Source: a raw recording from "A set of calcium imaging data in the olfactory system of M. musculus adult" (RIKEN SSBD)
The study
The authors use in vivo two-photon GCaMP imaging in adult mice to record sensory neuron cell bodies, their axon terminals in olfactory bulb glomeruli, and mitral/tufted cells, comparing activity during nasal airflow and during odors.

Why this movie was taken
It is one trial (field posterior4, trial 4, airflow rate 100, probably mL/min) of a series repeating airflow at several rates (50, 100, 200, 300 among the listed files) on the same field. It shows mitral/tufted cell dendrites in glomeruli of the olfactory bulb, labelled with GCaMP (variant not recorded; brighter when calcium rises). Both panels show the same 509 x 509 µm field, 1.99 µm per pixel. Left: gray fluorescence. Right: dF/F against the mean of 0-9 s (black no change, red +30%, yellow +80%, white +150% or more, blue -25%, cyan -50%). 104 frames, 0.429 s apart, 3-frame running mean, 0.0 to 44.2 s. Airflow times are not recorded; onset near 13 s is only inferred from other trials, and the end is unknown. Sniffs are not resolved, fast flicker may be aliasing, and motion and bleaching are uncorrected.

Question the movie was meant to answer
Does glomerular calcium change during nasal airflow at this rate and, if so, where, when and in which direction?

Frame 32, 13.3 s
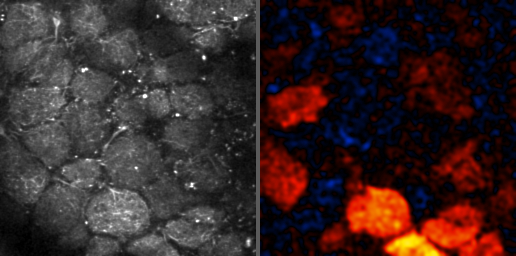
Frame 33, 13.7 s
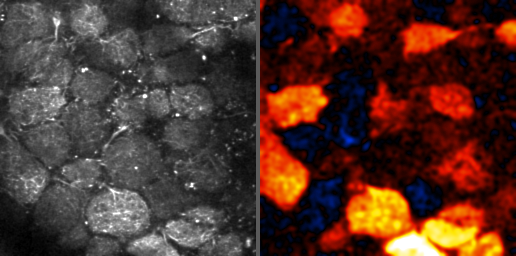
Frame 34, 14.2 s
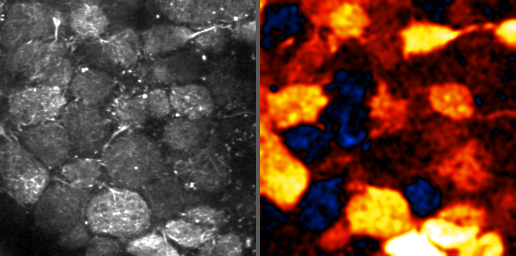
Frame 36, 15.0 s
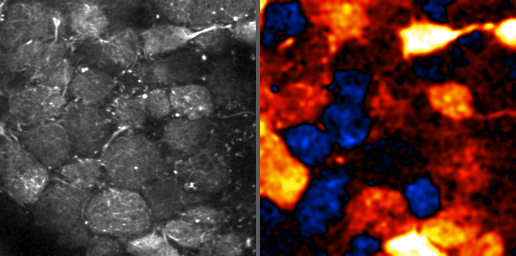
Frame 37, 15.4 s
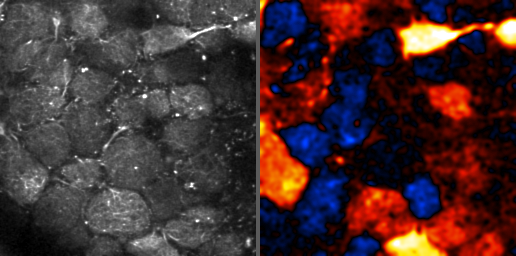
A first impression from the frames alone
One glomerulus shows slow repeated peaks about 2.5-3.5 s apart. Mitral/tufted calcium peaks near 14, 17, 20 and 22.7 s across nearly the whole territory, then the cycling dies out after the second wave. Most neighbours simply decay. According to the notes, other trials peak within about 1 s of the same times, which argues against free-running breathing. The period is slower than a typical mouse sniff cycle. Airflow onset might reset slow bursting of external tufted cells or a local inhibitory feedback loop. An aliased faster rhythm, sampled at 0.429 s and smoothed, remains possible.

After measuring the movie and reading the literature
Slow calcium waves look like undersampled 2 Hz rhythm
One patch of the mouse smell centre seems to pulse every 3 seconds during nasal airflow, but the timing of the microscope's scan lines indicates that it is really pulsing about twice a second, perhaps in step with pulsed air, and that the slow frame rate makes this look slow.

The large glomerulus does show repeated calcium peaks in this trial: 14.2, 16.7, 20.2 and 22.7 s, against a baseline SD of 0.025. They return in three of five other movies, blur in 50_4 and are nearly absent in 300_4. They are missing before onset and after 30 s. They do not fade; they stop with the response. Nor is the glomerulus alone: 13 of 144 traces, in 6 of 24 glomeruli, pass one fixed criterion.

The untested part must come first. No airflow or breathing trace exists and the field cannot be re-imaged faster here, so the true frequency and its cause are inferred.

Sampled at 2.33 frames per second, a 2.0 Hz rhythm folds to 0.33 Hz, a 3 s period. The laser reads line by line, which partly breaks this ambiguity. A true 3 s event should appear 1.7 ms per row earlier going down; a 2 Hz rhythm 10 ms later. Simulated movies, with the same 3-frame averaging, return -1 and +10. The large glomerulus gives +7.5, +11, +12.5 and +8.5 in its four rhythmic movies, with little column slope. Its onset step, a slow event, is negative in 6 of 6 movies, -0.9 to -4.3. With line times, the best frequency is 1.98-2.02 Hz in 8 of 8 fits of this and the left glomerulus, and 39 of 40 vertical strips of the large one favour it.

Not everything agrees. The alias wins 10 of the 13 traces; two in 50_4 and one in 300_4 favour a slow rhythm. Gains in fit are modest, 0.02-0.08 in R2. Two of four slopes in the large glomerulus miss the exact prediction. The left glomerulus is less clean: 27 of 36 strips, lower slopes by another method and one column slope larger than the row slope. So the claim is kept to the large glomerulus at rates 100 and 200; a slow wave running down the image there remains possible.

The source is probably pulsed airflow. The record says the study used artificial sniffing or continuous flow, and the corrected phase repeats within about 0.12 s across four trials. Trial locking, which the first reader used against a breathing-like rhythm, is what a triggered pump gives. Natural breathing is not excluded.

The nearest opened paper shows sniff-locked calcium at 30 Hz (PMC7378796); breathing aliased into slow signals is known in rat fMRI (PMC6230988). The likely source paper could not be read. What remains is a sampling artefact of ordinary airflow-locked activity, with no new biology shown.

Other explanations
1. True 0.3 Hz bursting of external tufted cells or slow inhibitory loop (about 4%): predicts -1.7 ms/row; found +7.5 to +12.5 in 4 of 4. Trial locking does not favour it, since a triggered pulsed flow would also lock: the line-corrected 2 Hz phase varies by about 0.12 s over four trials, about a quarter of the cycle.
2. True slow wave travelling down the image inside the glomerulus (about 7%): mimics the slope and is not excluded. It must avoid the column axis and roughly match, by coincidence, the slope its period predicts, in two glomeruli. The imperfect slopes and three exceptions keep it alive.
3. Alias of 2.66 or 4.33 Hz: worse than 2.0 Hz in all 8 line-timed fits of the large and left glomeruli. 2.66 Hz would fit if the image were flipped top to bottom; the onset slope argues mildly against.
4. Natural breathing near 2 Hz as the source of the alias: not excluded; the rhythm is missing before and after the response, which favours imposed airflow.
5. Motion, bleaching, saturation: no sign (drift at most 0.3 px, 0.1% saturated, late baseline near zero in this movie).
6. Processing: the 3-frame running mean passes a 3 s rhythm at about 0.75 and can make noise look slow, but not repeat across movies or run down the rows; simulations included it. Display gamma and blur do not depend on time.

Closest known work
PMC7378796 (opened, passages), nearest: sniff-locked GCaMP signals in sensory neurons and mitral/tufted cells at 30 Hz; describes Iwata 2017 as reporting phase advance with faster artificial airflow. Same: airflow-rate rhythm. Differs: no undersampling. 
PMC6230988 (opened, passages): breathing aliased into slow rat fMRI signals. Same error; different method.
PMC6597857 (opened, passages): artificial-inhalation imaging; clean-air responses in 9.5% of superficial tufted cells; mentions 2 Hz artificial inhalation in earlier work.
PMC8059884 (opened, passages): inhalation-linked glutamate dynamics. PMC8007577 (opened, passages): airflow mechanosensitivity.
PMC7244196 (abstract only): true infra-slow oscillation in accessory bulb mitral cells; a real slow rhythm, in a different structure.
Left as new: nothing biological; only that line timing exposes the alias in this dataset.

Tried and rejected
Fits averaged over all pixels did not separate airflow from baseline. Whole-field circular row fit is confounded by different glomerular phases and also gave high column scores. Slopes of small glomeruli (bottom, top_r, bright) and of offset responses were too scattered to use. Earlier wording that geometry controls abolish the signal was too strong: with columns as the slow axis, or rows reversed, 2.0 Hz falls below 0.33 Hz in 4 of 4, and reversal moves the preference to the mirror 2.66 Hz in three and a tie in one, as expected. Splices, drift and saturation checked and rejected.

